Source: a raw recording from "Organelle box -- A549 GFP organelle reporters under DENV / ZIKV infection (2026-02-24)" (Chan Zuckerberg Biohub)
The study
Live A549 human lung adenocarcinoma cells, each well carrying one GFP-tagged organelle marker, were imaged in 3D every 6 h on a spinning-disk confocal, in two uninfected wells, one Dengue-virus well and one Zika-virus well. The collection lets organelle and cell appearance be compared across these conditions.

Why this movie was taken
It is one of 17 uninfected control fields (wells A2 and B2) for this marker, from well B2; 9 Dengue (C2) and 9 Zika (D2) fields share its layout and fixed contrast. Nobody chose it for its content. Left: GFP-tagged TOMM70, marking the mitochondrial outer membrane, as a maximum projection that may not span the cells' whole depth; gamma 0.7, reduced in size, and the brightest parts can saturate. Right: the same field in label-free phase, one plane. 0.352 µm per pixel. Only 4 frames, at 0, 6, 12 and 18 h after the first; cells can move, divide or detach unseen between them. No correction for bleaching, drift or focus was added. Fields of one well may overlap and are not independent replicates.

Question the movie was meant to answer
Without virus, how do the cells and their TOMM70-labelled mitochondria look over 18 h, as a baseline for the infected wells?

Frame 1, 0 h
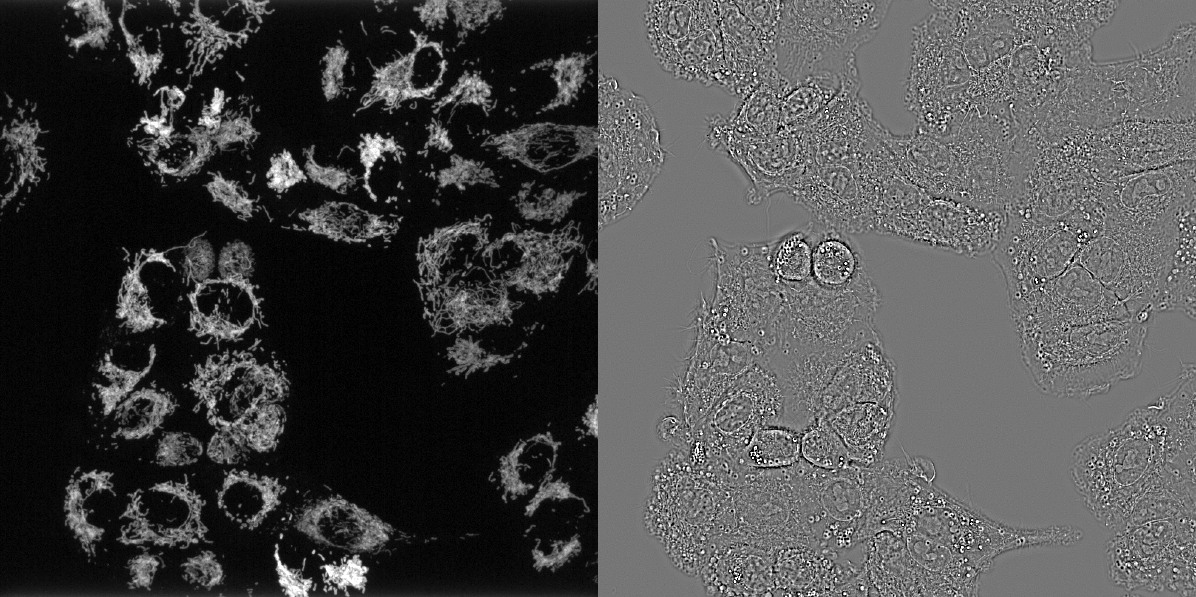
TOMM70 is a receptor on the mitochondrial outer membrane that takes precursor proteins, many of them metabolite carriers, from Hsp70 and Hsp90 and passes them to the import pore. Its GFP tag therefore outlines whole mitochondria but does not report their membrane potential or respiration. Fusion, fission and transport along microtubules keep reshaping this network. In other work, TOMM70 also relays antiviral signals from MAVS, and dengue and Zika remodel mitochondria, so this well shows how much the network varies without virus.

These A549 cells form spread epithelial islands with open substrate still to colonise. Most interphase cells hold thread-like tubules and shorter pieces around the nucleus, many as rings or crescents, with fewer reaching the thin periphery. A few cells carry much brighter, clumped mitochondria, perhaps from higher expression of the tagged protein or denser packing; stress is also possible.

The population is probably proliferating: two pairs of rounded, adjoining cells look like sisters finishing division. In the upper pair, TOMM70 is dimmer and fills each cell with a fine, evenly spread meshwork, as expected when mitochondria are dispersed for inheritance. One frame cannot show that division, so detaching neighbours remain a less likely alternative.

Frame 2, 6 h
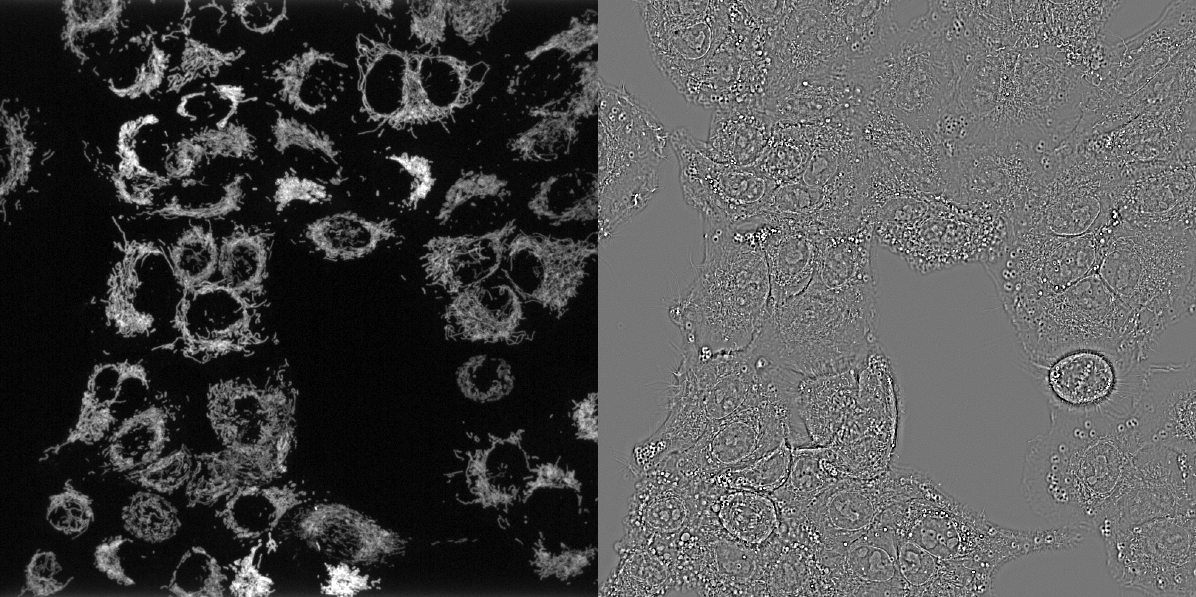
The upper rounded pair has flattened back into interphase, as expected of sisters leaving mitosis. Their dim, even TOMM70 meshwork has become tubules gathered around each nucleus, some crossing above or below it. This strengthens the division reading over detachment. The lower pair has probably flattened too, though crowding makes its tracking less certain.

Two more cells have rounded. One stands at the lower edge of the right-hand island, held by fine retraction fibres. Its mitochondria form a dim ring around an empty centre crossed by an oblique bar in phase, as expected of a metaphase plate, though no label marks DNA. The other lies inside the lower-left island; its mitochondria are short pieces scattered through the whole body, and no nuclear outline shows, which suggests another stage of mitosis.

Spreading and migration, perhaps helped by division, have cut the uncovered substrate from about 28 to 19% of the field. The gap between the upper islands has closed, and the lower-right cells have spread a thin sheet beneath the rounded cell toward the lower-left protrusion, so the central space, open to the field's edge at 0 h, is now almost or fully enclosed. Tubules, rings and crescents still dominate. Bright, clumped cells persist near their earlier sites without visible collapse, so rapidly lethal stress is unlikely; expression or packing remain possible.

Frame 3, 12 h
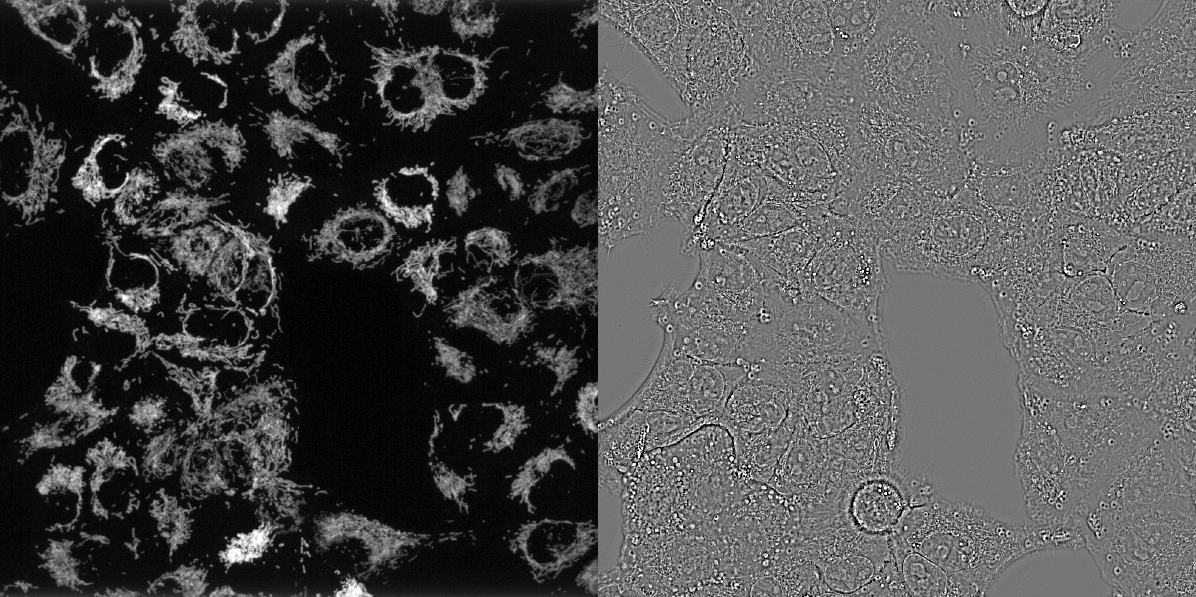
The islands keep filling the substrate, now uncovered over about 12% of the field, and the flattened, joined cells around the central space have become a continuous border. Neither rounded cell of 6 h remains. The one on the right has probably divided and respread, since two small mitochondrial groups lie near its site, though a six-hour gap cannot exclude detachment. Another cell has rounded up at the edge of the lower-left island, and one more, with a dim, fine meshwork, is cut by the field's upper edge; both fit continued proliferation. The first shows no clear TOMM70 ring, perhaps because much of it lies above the projected depth.

Mitochondria keep rearranging inside interphase cells. The probable upper sisters now crowd together, with long tubules curving along the side facing the open space; a neighbour has gathered its left-hand mass into a cap below its nucleus. One bright clump near the upper centre seems to have opened into a perinuclear ring. If this is the same cell, its mean brightness fell by about a fifth as the mitochondria spread over more area, while its total signal stayed within about 15%. Packing therefore contributes to its brightness; the opened ring is still brighter than its neighbours', so higher tagged-protein expression may add to it. No general fragmentation or collapse appears.

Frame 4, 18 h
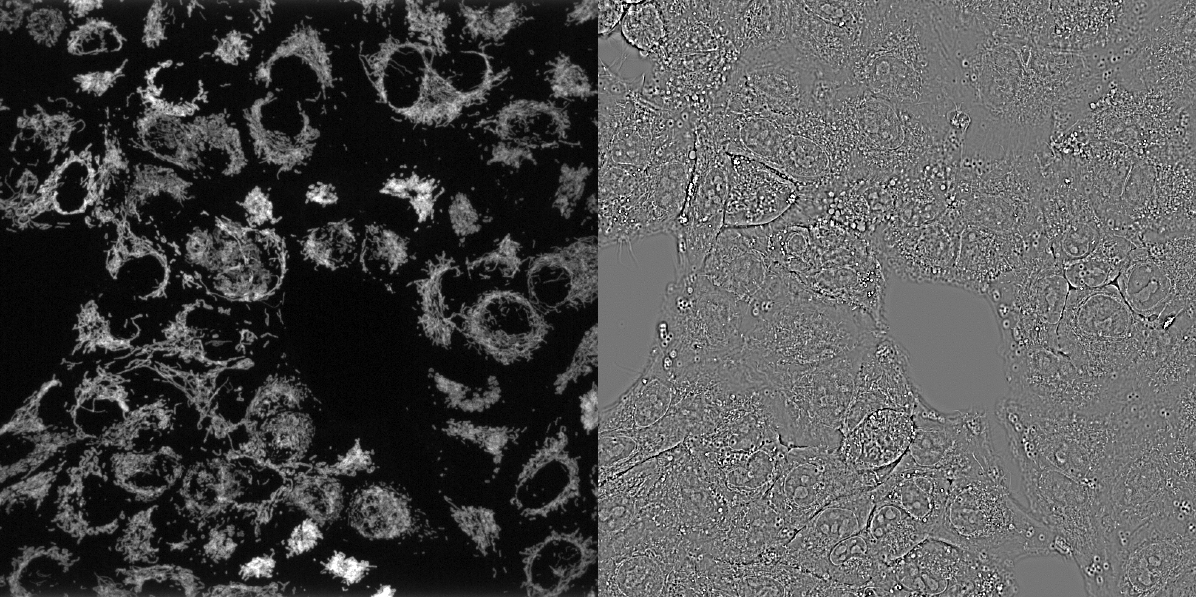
Probable proliferation and migration keep filling the sheet, leaving about 6% of the field uncovered. Near the upper edge of the central space, one perinuclear TOMM70 ring has been replaced by two compact masses of nearly equal signal in cells separated by a visible border, most likely sisters that divided and respread unseen. The rounded lower cell has also gone; flattened cells now occupy its site and have advanced into the space from below, moving its lower border about 40 µm. It probably respread after mitosis, but which cells descend from it is unclear. Two adjoining rounded cells with dim, fine meshwork now stand in the upper-left corner, so division probably continues. Above the lower island, a thick cell carries a similar meshwork and may be near mitosis or piled up by crowding.

Left of the space, mitochondria form long, branching bundles, probably aligned along microtubules in stretched cells. Near the upper centre, the bright ring seems to have compacted again, suggesting reversible packing. Near the bottom edge, one bright clump has given way to two, each with roughly half its signal, which fits daughters sharing a bright mother's mitochondria; another has moved in from the edge. A second bright clump, in the upper centre, has been replaced by two unequal ones, through division or a split around one nucleus. Through 18 h, intact but variable networks persist, without general fragmentation, as the uninfected baseline.

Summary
TOMM70-GFP outlines mitochondria, which cells reshape by fusion, fission and transport along microtubules, and disperse for inheritance at mitosis. At 0 h, spread A549 islands held perinuclear tubules, rings and crescents, plus a few much brighter, clumped cells. Two rounded pairs looked like sisters finishing division. By 6 h the upper pair had flattened and its fine meshwork had become perinuclear tubules. Two other cells had rounded, one with a dim mitochondrial ring around an empty centre, one with scattered short pieces, both suggesting mitosis. By 12 h flattened cells occupied their sites, and a different cell had rounded at the lower left; that one was gone at 18 h, when two similar compact masses, probably sisters, replaced a ring above the central space and a new rounded pair stood in the upper-left corner. Meanwhile, spreading, migration and probable division joined the upper islands and all but enclosed the central space by 6 h, then shrank it; uncovered substrate fell from about 28 to 19, 12 and 6% of the field. Mitochondria stayed tubular, with long branching bundles left of the space at 18 h.

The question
Partly. All four frames show the baseline: mostly perinuclear tubular networks, varying widely in shape and brightness, with no general fragmentation or collapse while the sheet fills. The share of network length in short pieces stayed near 11% throughout; the same measure rose from about 10.5 to 14% in one Zika field, where fragmentation is visible, but reached almost 13% in one control field of well A2. The frames at 0 and 6 h best show a probable return from division to interphase; every frame contains rounded cells without virus. Compact, dim or bright mitochondria are therefore not specific to infection, and comparisons should allow for cell cycle and crowding. In other work, dengue impairs mitochondrial fusion in A549 cells (PMC4696832) and Zika fragments mitochondria in neural cells (PMC7785723). Six-hour gaps hide fusion, fission and most divisions, TOMM70-GFP does not report mitochondrial function, and one field cannot give the well's variability or establish what the viruses change.

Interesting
1. Two nucleus-sized voids near the upper right share a mitochondrial partition at 6, 12 and 18 h, and phase already shows two adjoining nuclei there at 0 h, with mitochondria between and below them. No clear cell border is visible between the voids at 6 to 18 h. This could be a binucleate cell after failed cytokinesis, or two sisters kept close. Confidence in the persistent pairing is moderate; in binucleation, low to moderate. Test with DNA and membrane labels and imaging every 10 minutes.

2. A few cells stay far brighter than their neighbours, yet their total projected signal is similar to that of ordinary cells and occupies a smaller area, so dense packing may explain much of it; a maximum projection hides stacked mitochondria, so higher expression is not excluded. By 18 h one bright clump near the bottom had become two with roughly half its signal each, as if shared by daughters. Confidence is moderate for packing, low for expression, inheritance or overexpression causing clumping. Test by tracking lineages and comparing GFP summed over full depth with mitochondrial shape and an untagged outer-membrane marker.

3. Rounded cells show different mitochondrial layouts: fine meshwork in pairs at 0 and 18 h, a hollow ring and scattered pieces at 6 h. These may be successive mitotic stages, with the spindle region excluding mitochondria before dispersal into daughters; an oblique bar in phase crosses the hollow ring, as a metaphase plate would. Confidence is moderate, because depth of projection could contribute. Test with chromosome and tubulin labels in full-depth, minute-scale stacks.

